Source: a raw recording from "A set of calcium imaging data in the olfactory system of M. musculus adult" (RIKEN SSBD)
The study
In vivo two-photon GCaMP imaging at several stages of the adult mouse olfactory system (sensory neuron cell bodies, their axon terminals in glomeruli, mitral/tufted cells), comparing activity during nasal airflow and during odors. It is a collection of many recordings, not selected for what each shows.

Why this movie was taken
It is one of a series of short scans of the dorsal olfactory bulb recording ongoing activity in an anesthetized mouse. Mitral/tufted cell dendrites in glomeruli carry GCaMP3 (brighter when calcium rises). No odor is listed; sniff times and airflow condition are unknown. Both panels show the same 509 x 56 µm strip. Top, gray: fluorescence, fixed contrast, lightly smoothed. Bottom: dF/F against the mean of the whole movie, 5 µm blur: black no change, red +12%, yellow +32%, white +60% or more, blue -10%, cyan -20%. Because the reference is the movie mean, not a resting baseline, blue means below average only. Detector offset is not subtracted; motion and bleaching are uncorrected, so either could also change the colors. 120 frames, 0.061 s apart, 0.0 to 7.3 s. No glomeruli are outlined or labeled.

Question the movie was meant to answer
Without a listed odor, does dendritic calcium change over these seconds, and if so where, when, and with any regular rhythm?

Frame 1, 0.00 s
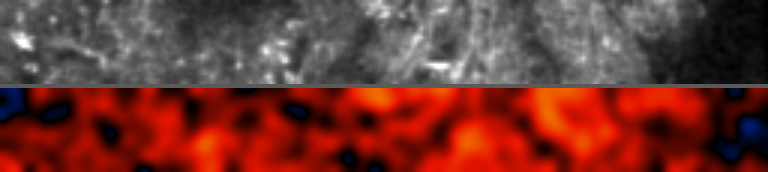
Mitral and tufted cells are the bulb's output neurons. Each sends an apical dendrite into a glomerulus, where its tuft receives glutamate from sensory axons expressing one odorant receptor type, while periglomerular and short-axon cells shape that input. Spikes and synaptic drive let calcium into the tufts, and GCaMP3 brightens, lagging and smoothing the electrical events over a few hundred milliseconds. In other work, airflow alone can activate sensory neurons, which are partly mechanosensitive (PMC8007577). Anesthetized rodents breathe at about 2–4 Hz, and many tufted cells follow that rhythm (PMC7378796). Tufts also fire spontaneously, so a rhythm here, without sniff timing, would suggest respiratory drive but not prove it.

The strip crosses fine, tangled dendritic neuropil, with small bright profiles that are probably dendrites cut in cross-section or small cell bodies. It ends at a nearly signal-free zone, perhaps a vessel or unlabelled tissue, whose dF/F is mostly noise. At the start, dendritic calcium appears above its movie average almost everywhere: by about 5–11% when averaged over a territory, and most in the dense neuropil near that zone, where small spots reach nearly 20%. The tufts may therefore be in a shared active phase, unevenly strong between neighbouring patches. One frame cannot separate this from early fluorescence that later bleaches, or from a focus shift; a repeated fall and recovery would favor calcium.

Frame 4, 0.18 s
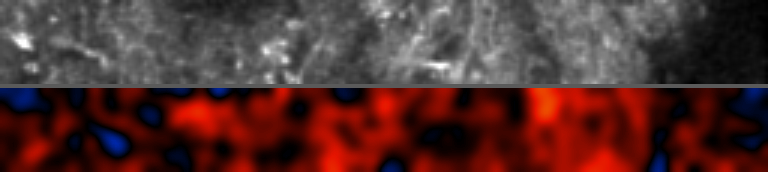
Calcium in the tufts appears to be draining away across most of the strip, as expected if a bout of firing ended around the start of the recording and pumps and exchangers are now clearing the ions. Territories that began about 5–11% above their average are mostly at 2–5% by now. The decline is uneven. The neuropil around and just beyond the long, streak-like dendrites mid-strip loses roughly two thirds of its excess, while the dense neuropil beside the signal-free zone still holds about 8%. Tufts just past the bright profiles have already turned around, dipping to 3% at 0.12 s and returning to 6%. These territories may belong to different glomeruli with different residual drive, though no outlines confirm that.

The dendrites and bright profiles stay in place, which argues against a sideways shift but not a small focus change. A fall over less than 0.2 s fits GCaMP3, which releases calcium with a half-time near 0.13 s at body temperature (PMC4630588), yet rapid early bleaching could also contribute; only a later recovery would separate them. Small islands that flip sign between frames are mostly noise.

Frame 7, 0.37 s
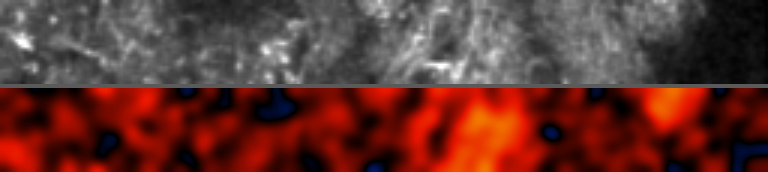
Tufts in one territory have begun a strong fresh calcium rise, so at least some dendritic populations are being driven again. The neuropil around and just beyond the streak-like dendrites climbs from about 2–5% above its average at 0.25 s through 0.31 s to an average of about 12% now, reaching 20% in its core. The raised area is about 85 µm wide with a brighter core of about 50 µm, close to the median mouse glomerulus of 78 µm (PMC12686850). That would suit one glomerulus, where sister tufts share sensory input and excite one another. A small patch at the edge of the signal-free zone rises one frame sooner, reaching most of its height by 0.31 s.

The rise is not confined to them. Tufts at the far end recover from 2–3% to nearly 6%, and those before the bright profiles, which had sunk to about zero, regain about 4%. The dense neuropil and the stretch just past the profiles fall over the same frames. Bleaching cannot produce recoveries, so calcium entry after renewed firing is the likelier cause. The dendrites stay in place, but a slight focus change remains possible, especially at the steep edge. One rise shows no rhythm.

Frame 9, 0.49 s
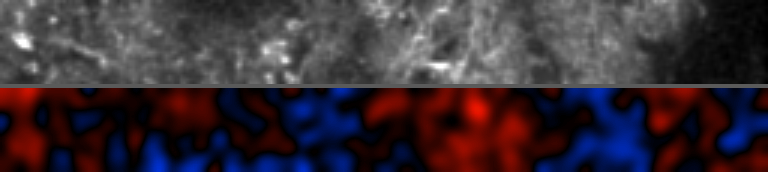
The tufts around and beyond the streak-like dendrites have passed their calcium peak and are clearing it, while still holding more than their neighbours. Their patch stays about 10% above average at 0.43 s, with a core near 18%, so the rise no longer rests on one frame. By 0.49 s it is down to about 4%, and the dense neuropil toward the signal-free zone slips below its average. The edge patch follows the same course, from 18% at its brightest spot to about 4%, so a common drive to both is plausible. Movement at that steep border could exaggerate the change there.

Nearly the whole strip drops together, mostly in one 0.06 s step. The speed does not rule out calcium. GCaMP3 releases calcium with a half-time near 0.13 s at body temperature (PMC4630588), and the movie average is not a resting level, so the fall may be the start of clearing a larger excess. A slight focus shift or brightness fluctuation could still add to so shared a step. No repeat has yet appeared to suggest a rhythm.

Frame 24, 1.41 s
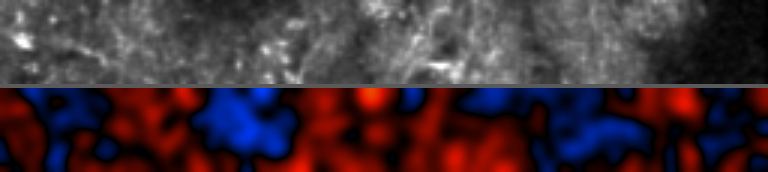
The tufts now rise and fall in step with a regular beat, the first sign of rhythmic drive. In the streak-dendrite territory, calcium signal peaks at 0.74 and 1.10 s, after the earlier peak at 0.37 s, and dips at about 0.55–0.61, 0.92–0.98 and 1.29 s. The peaks are spaced 0.37 s apart, or 2.7 per second. Each swing is small, from about 1–2% below average to about 7% above just beyond the streaks, and the edge patch follows with the same timing. The rate matches breathing in anesthetized mice and is slower than their heartbeat, about 150–183 breaths against 236–284 beats per minute (PMC8222234).

Sniff-linked input is therefore plausible, though breathing also moves the brain. The tissue slides sideways by no more than about 0.3 µm, and the streak-like dendrites are not measurably crisper at the peak at 1.10 s than at the dips, so no focus change is evident, although a slight one could escape notice. Tufts do not all share the beat: those just past the bright profiles peak later than the streaks in this cycle or ahead of the next, at about 5% by 1.35–1.41 s, while the streaks are only recovering. The stretch before the profiles stays the lowest.

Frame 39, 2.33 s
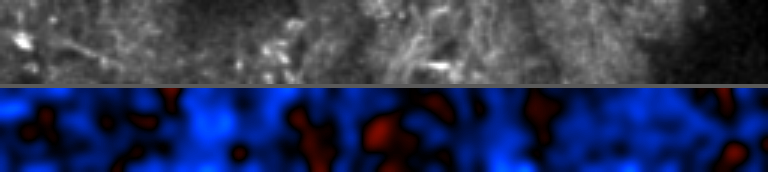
The tufts keep the same beat at lower amplitude, with no sustained calcium rise across the strip. The streak-dendrite territory peaks at 1.47, 1.78 and, weakly, 2.15–2.21 s, still roughly 0.37 s apart. Averaged over the tufts just beyond the streaks, the peaks shrink from about 6% to 4% to 2% or less. Weaker input on each breath could explain the fading, as could lower excitability of the tufts.

Tufts just past the bright profiles run ahead of this beat by about a quarter of a cycle. They peak at about 1.35–1.41, 1.72 and 2.02 s, when the streak territory is only climbing or still near its dip. A brightness change shared by the whole strip could not create such a lead. In other work, tufted and mitral cells prefer different phases of the sniff (PMC7378796), so these tufts may belong to another glomerulus with its own timing.

The stretch before the profiles remains about 2–4% low until 1.90 s, touches its average at 1.96–2.09 s and falls again. By 2.33 s nearly all the neuropil is low, by about 2–6%. This is a dip of the beat added to a slower downward drift, which lower firing or bleaching could produce.

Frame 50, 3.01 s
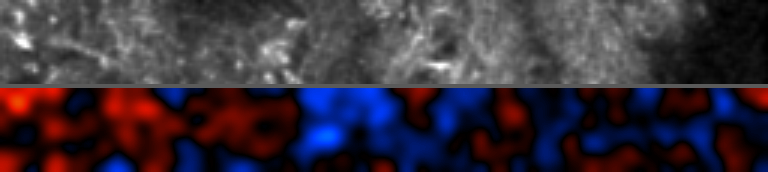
Tufts in the stretch before the bright profiles, until now among the lowest, fire what looks like a local bout, the best candidate so far for a glomerular calcium event. Their neuropil climbs from about 8% below average at 2.39 s to 6% above at 2.58 s and 10% above at 2.70 s, with a core near 17%, then declines to about 1% by 3.01 s. A rise over three or four frames and a fall over about 0.3 s suit GCaMP3. The raised patch is about 75 µm wide, near the 78 µm median of mouse glomeruli (PMC12686850). It ends sharply among the profiles, and the neuropil past them stays 2–5% low throughout.

The bout starts with a beat. The streak-dendrite territory rises at the same moment, to about 8% at 2.58 s, falls below average by 2.76 s and makes a smaller peak at 2.88–2.94 s, so its rhythm continues unbroken. The tufts before the profiles outlast that cycle, as if one breath triggered a longer burst there. Tufts at the end farthest from the signal-free zone start later, reach about 7% at 2.88 s and stay raised. Locally differing drive explains this staggering better than one movement of the tissue; a focus change confined to each patch is not excluded.

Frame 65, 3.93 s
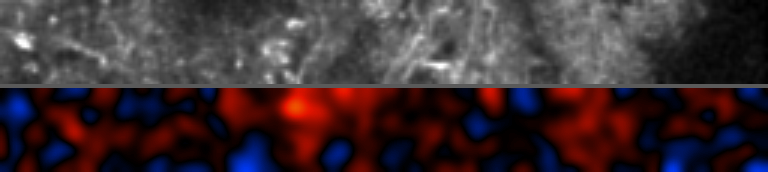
Tufts around and beyond the streak-like dendrites again follow the beat, with one strong cycle. Their neuropil goes from about 5% below average at 3.13–3.19 s to nearly 10% above at 3.31 s just beyond the streaks, fades to about zero by 3.50 s, peaks again near 6% at 3.62 s and falls below average at 3.80 s. These peaks keep the spacing of earlier ones, about 0.3–0.4 s, so they extend the breathing-rate rhythm. The strength varies from cycle to cycle while the timing hardly does, as expected if each breath recruits a different amount of firing. The falls last about 0.2 s, within reach of GCaMP3 when the excess is only partly cleared.

The bout before the bright profiles has ended, with tufts there about 3% below average at 3.19 s. Their later swings, within about 3% of average, are much smaller than the 10% event at 2.70 s, which therefore remains distinct. The dense neuropil stays near or below average, to about 4% low at 3.56 s, before rising slightly at the end. Neuropil just past the profiles reaches about 4–5% on average at 3.87–3.93 s, when the streak territory is near its dip, so it still runs ahead of its neighbour.

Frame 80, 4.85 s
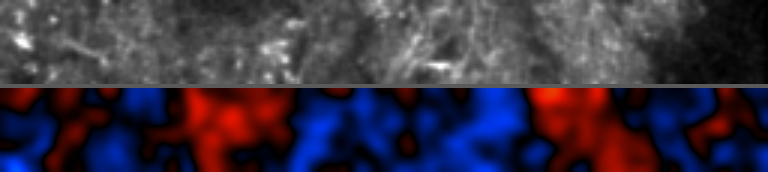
Tufts in the stretch before the bright profiles fire again in the same place as the 2.58 s bout, which strengthens the case for a glomerulus with its own bursts. Their neuropil jumps from about 3% at 3.99 s to 9% at 4.05–4.11 s, over a patch about 70 µm wide, falls to about 3% by 4.23 s and lingers at 1–2%. A weaker rise of about 5% follows at 4.78–4.85 s. The first loss takes the excess to half within about 0.1 s, fast for GCaMP3, so the falling phase of the beat or slight motion probably adds to it. The two strong bouts start about 1.5 s apart, close to four beats.

The streak-dendrite territory keeps the beat through peaks at about 3.99 and 4.36 s. After that it sinks, about 5% low just beyond the streaks at 4.60 s and again at 4.85 s, with only a slight recovery at 4.78 s. The dense neuropil follows a third course: low at 4.17–4.23 s, it climbs to 5–6% at 4.36–4.48 s and is raised again at 4.78–4.85 s. Each raised patch at 4.85 s is about 65 µm wide, with low neuropil between them. Separately driven glomeruli explain this better than one movement shared by the strip.

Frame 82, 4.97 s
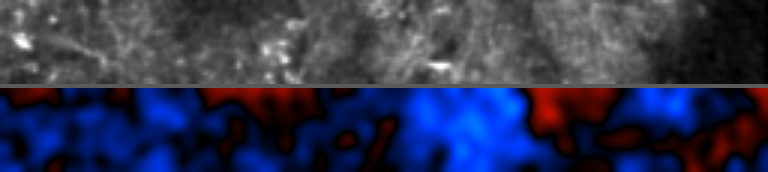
Tufts across the strip enter a dip of the beat, and calcium signal falls in all three mid-strip territories at once. The neuropil before the bright profiles goes from about 5% above average at 4.85 s to its average at 4.97 s, keeping only a thin strip slightly raised along one edge. The dense neuropil loses most of its excess too. A loss of 5% of the fluorescence over two frames is within reach of GCaMP3, so the fall neither contradicts the earlier rise nor proves it was firing.

Tufts around and beyond the streak-like dendrites sink furthest, to about 9% below average across about 75 µm. Weaker sensory drive or local inhibition could lower their calcium between breaths. Their deficit stops abruptly at a darker band of tissue, beyond which the dense neuropil remains near or slightly above average. The streak-territory peak and the dense neuropil's slower rise have met at this same band in earlier cycles, so it probably separates two glomeruli, with the band itself perhaps being the shell of small cells around them.

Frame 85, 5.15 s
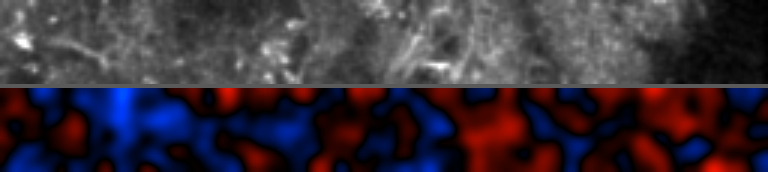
Tufts around and beyond the streak-like dendrites answer the next beat with a quick calcium rise. Just beyond the streaks, their neuropil is about 6% below average at 5.03 s, about 5% above at 5.09 s and still 3% above at 5.15 s, when the part that stays raised is about 40–50 µm wide. The rise comes 0.3–0.4 s after the weak beat of about 4.78 s, as the rhythm predicts. One frame is enough for GCaMP3 to brighten after a synchronous burst, because its fluorescence rises with a half-time near 35 ms when calcium is high (PMC4630588). The streaks are slightly crisper at 5.09 s, within their usual frame-to-frame variation, so tissue returning toward focus may contribute but is not needed.

The edge patch rises in the same frame, and the streak-like dendrites themselves recover to about 2% above average, whereas tufts between the far-end dendrite and the bright profiles stay mostly low. A brightness change shared by the whole strip therefore cannot account for it. The dense neuropil, which had lost its excess by 5.03 s, is raised only by about 2%, so the two sides of the darker band still respond with different strength.

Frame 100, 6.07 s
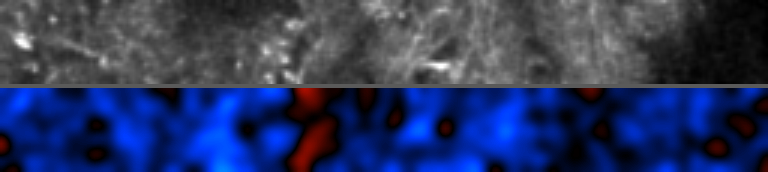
Tufts from the streak-like dendrites to the edge of the signal-free zone continue the breathing-rate beat, superimposed on a slow decline. Their signal peaks at 5.46 and 5.83 s, 0.37 s apart and in step with the 5.09 s rise. It dips at about 5.27, 5.64 and 6.07 s, and each dip is about as deep as or deeper than the last: just beyond the streaks, about 3%, 5% and then 7% below average. The rate suits inhalation-linked input to the tufts. Breathing also moves the brain, but the dendrites slide by only a fraction of a micrometre and do not sharpen consistently at the peaks, so motion has little visible support.

The beat is not equal everywhere. At 5.83 s tufts beyond the streaks reach about 5%, the dense neuropil 3%, and those at the far end remain 2% low and then sink to 6% below average by 5.95–6.01 s. At 6.07 s nearly all the neuropil is low except a narrow patch just past the bright profiles, which sits near its average with raised spots. Those tufts have usually run ahead of their neighbours, so being the first to recover here is consistent with their earlier phase.

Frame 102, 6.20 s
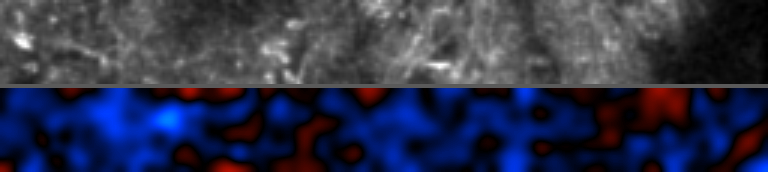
Tufts show a weak beat, partly recovering while most of the strip stays below its average calcium signal. The edge patch rises first, to about 2% above average at 6.13 s, and tufts before the bright profiles climb from about 6% low at 6.07 s to 1% low at 6.20 s. Just beyond the streak-like dendrites the signal recovers only from 7% to about 3% low, and tufts beyond the far-end dendrite remain low. The recovery falls 0.37 s after the 5.83 s peak, where the rhythm predicts one, so it is probably a breath that recruited little firing.

The narrow raised patch just past the profiles persists at 6.13 s and thins by 6.20 s, again leading its neighbours. The profiles themselves are as crisp as usual at 6.13 s or slightly crisper, so blurring does not explain that patch. Neuropil at the border of the signal-free zone has small spots about 6% above average. Local firing is possible there, but at such a steep border slight movement alone can raise dF/F.

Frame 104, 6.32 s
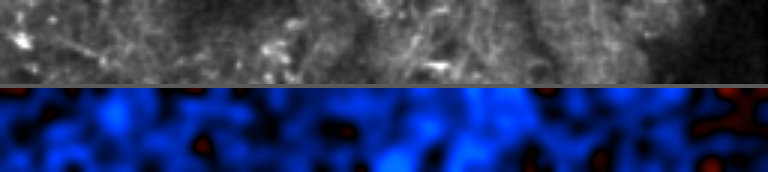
Tufts in the stretch before the bright profiles reach their weak peak a little after the rest and then fall with everyone else. Their neuropil averages only about 1% above its movie mean at 6.26 s, with spots near 5%, across roughly 65–70 µm. It is about 4% low at 6.32 s. The rise is one-tenth the size of the 2.58 s and 4.05 s bouts and looks like an ordinary beat, not a burst. Its delay of about one frame behind the other territories, and its sharp limit at the profiles, fit a glomerulus that follows the same rhythm slightly late.

By 6.32 s nearly all labelled neuropil is low, most strongly just beyond the streak-like dendrites, at about 8% below average. Weaker drive to those tufts is possible. This is the next dip of the beat, on top of a slow decline. It looks like a continuation of the 6.07 s low because the beat between them was so shallow.

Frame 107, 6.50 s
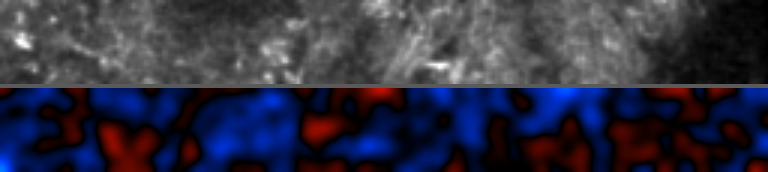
Tufts around and beyond the streak-like dendrites sit in the trough of the beat and then recover abruptly. Just beyond the streaks, their neuropil stays about 9% below average through 6.44 s and rises to about 2% below in one step by 6.50 s. The dense neuropil recovers in the same step, from 7% low to about 1% low. Synchronous calcium entry at the start of a new breath could do this, since GCaMP3 brightens much faster than it dims. The streaks are no crisper at 6.50 s than at 6.44 s, which gives no support to tissue returning toward focus. The trough is centred about 0.3 s after the 6.07 s low, close to the usual spacing.

Tufts before the bright profiles remain about 3% low at 6.50 s, again later than their neighbours. The narrow group just past the profiles is already at its average, with raised spots at both 6.44 and 6.50 s, so it leads once more. A tissue shift would not be expected to keep the same order of territories from cycle to cycle, so separate neural timing is the better reading, though not proven.

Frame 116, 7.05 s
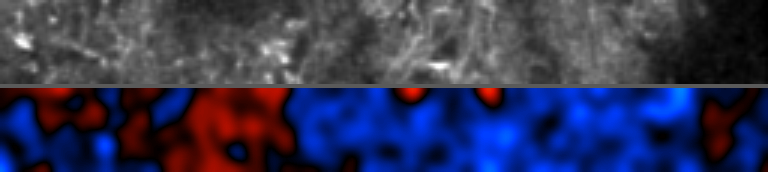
Tufts on either side of the bright profiles pass through the same beats at slightly different times. Neuropil from just beyond the streak-like dendrites through the dense neuropil reaches about 4–6% above average at 6.56–6.63 s, across about 130 µm, spanning two territories. It is near or below average at 6.74–6.81 s, where the streak territory is about 3–4% low and the edge patch about 7%. A smaller peak follows at 6.93 s, about 1–3% above average just beyond the streaks and at the far end, and by 7.05 s both mid-strip territories are about 6% low. The two peaks are about 0.3–0.4 s apart, keeping the rhythm.

Tufts before the profiles run late. They bottom at about 6% low at 6.81 s and peak at about 4% at 7.05 s, two frames after the others, with a sharp limit at the profiles. The opposite signs seen at 7.05 s are therefore a delay of about 0.1 s and not a lasting exchange of activity. Tissue tilting through focus could in principle do this, but the sharp border and repeated delay suit a separately timed glomerulus.

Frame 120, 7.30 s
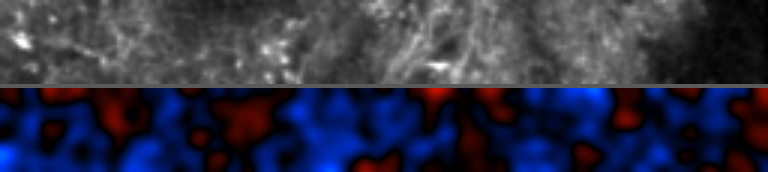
Tufts around and beyond the streak-like dendrites end the recording climbing out of one more dip of the beat. Just beyond the streaks, their neuropil is about 9% below average at 7.12–7.18 s, 3% below at 7.24 s and at its average at 7.30 s, where the rhythm predicts the next peak. The low comes about 0.37 s after the one at 6.74–6.81 s, so the spacing stays regular. The streaks are no crisper at 7.24 s than at 7.18 s, and renewed calcium entry is the simpler explanation.

Tufts before the bright profiles decline from about 4% at 7.05 s to their average by 7.18 s, and stay within about 1% of it. They never reach the low of the streak territory in this cycle, which fits their later and weaker response.

Across the movie, the beat at about 2.7 per second persists from 0.37 s to the end, while dendritic signal drifts down from its early high through calcium clearance, bleaching or both. The bouts at 2.58 and 4.05 s before the profiles stand out from it as local firing candidates. Breathing-locked input is the likely source of the beat, but no sniff record confirms it.

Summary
Mitral and tufted cells receive odor-receptor-specific input on dendritic tufts inside glomeruli. Synaptic drive and spikes admit calcium, which GCaMP3 reports with a lag, and pumps and exchangers then clear it. Dendritic signal began about 5–11% above its movie average, depending on the territory (0.00 s), lost most of that within half a second and drifted lower, to about 3–5% below average on the strip as a whole in the dips from 6.07 s on. Calcium clearance after earlier firing, bleaching or both could cause this.

On top of the drift, tufts rise and fall about every 0.37 s (2.7 per second), from 0.37 s to the end. The beat is strongest around and just beyond the streak-like dendrites and at the edge of the signal-free zone, typically swinging by about 5–15% from dip to peak. Tufts just past the bright profiles run about a quarter-cycle ahead of the streak territory, and those before the profiles run slightly late. The tufts before the profiles also fire two larger, local bouts of about 10% at 2.58–3.01 s and 4.05–4.23 s, with a weaker rise at 4.85 s.

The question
Yes: dendritic fluorescence changes without a listed odor, and with a regular rhythm. Nineteen peaks between 0.37 and 6.93 s are spaced 0.31–0.43 s apart, and three other scans of the series show the same rate, 2.7–2.8 per second. This matches breathing in anesthetized mice, about 150–183 breaths per minute, and is slower than their heartbeat, 236–284 per minute (PMC8222234). Breathing-linked input to the tufts is therefore the likely cause, as in other work (PMC7378796). It is not proven, because no sniffs were recorded and breathing also moves the brain. Against motion, the tissue slides by no more than about 0.3 µm, sharpness does not follow brightness, neighbouring territories keep different phases, and their borders are sharp. A slight focus change cannot be excluded. The speed of the changes does not exclude calcium, since GCaMP3 releases it with a half-time near 0.13 s at body temperature (PMC4630588).

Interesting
1. Traces stop resembling each other among the bright profiles and at the darker band before the dense neuropil, leaving coherent territories about 70–75 µm wide, close to the median glomerulus of 78 µm (PMC12686850). These are probably glomerular borders. Confidence is moderate. Mapping odor responses and labelling periglomerular cells would test it.

2. Territories keep different phases of one beat, spread over about 0.13 s. Receptor-specific airflow responses, or local inhibition, could set the timing. Confidence is moderate for the delays and low for the cause. Recording sniffs, blocking the naris and adding a calcium-insensitive red marker would separate sensory drive from movement.

3. The two large bouts before the profiles start about 1.5 s apart, close to four beats, as if occasional breaths trigger a longer burst. Confidence is low, with only two events. Longer recordings would show whether bouts favour one phase.

4. Tufts start in a shared high state that is not regained, and the three other scans also start high. This suggests something tied to scan onset, such as bleaching or a response to the laser or scanner, more than chance firing. Confidence is low to moderate. Repeated scans with varied dark intervals and laser power would help.

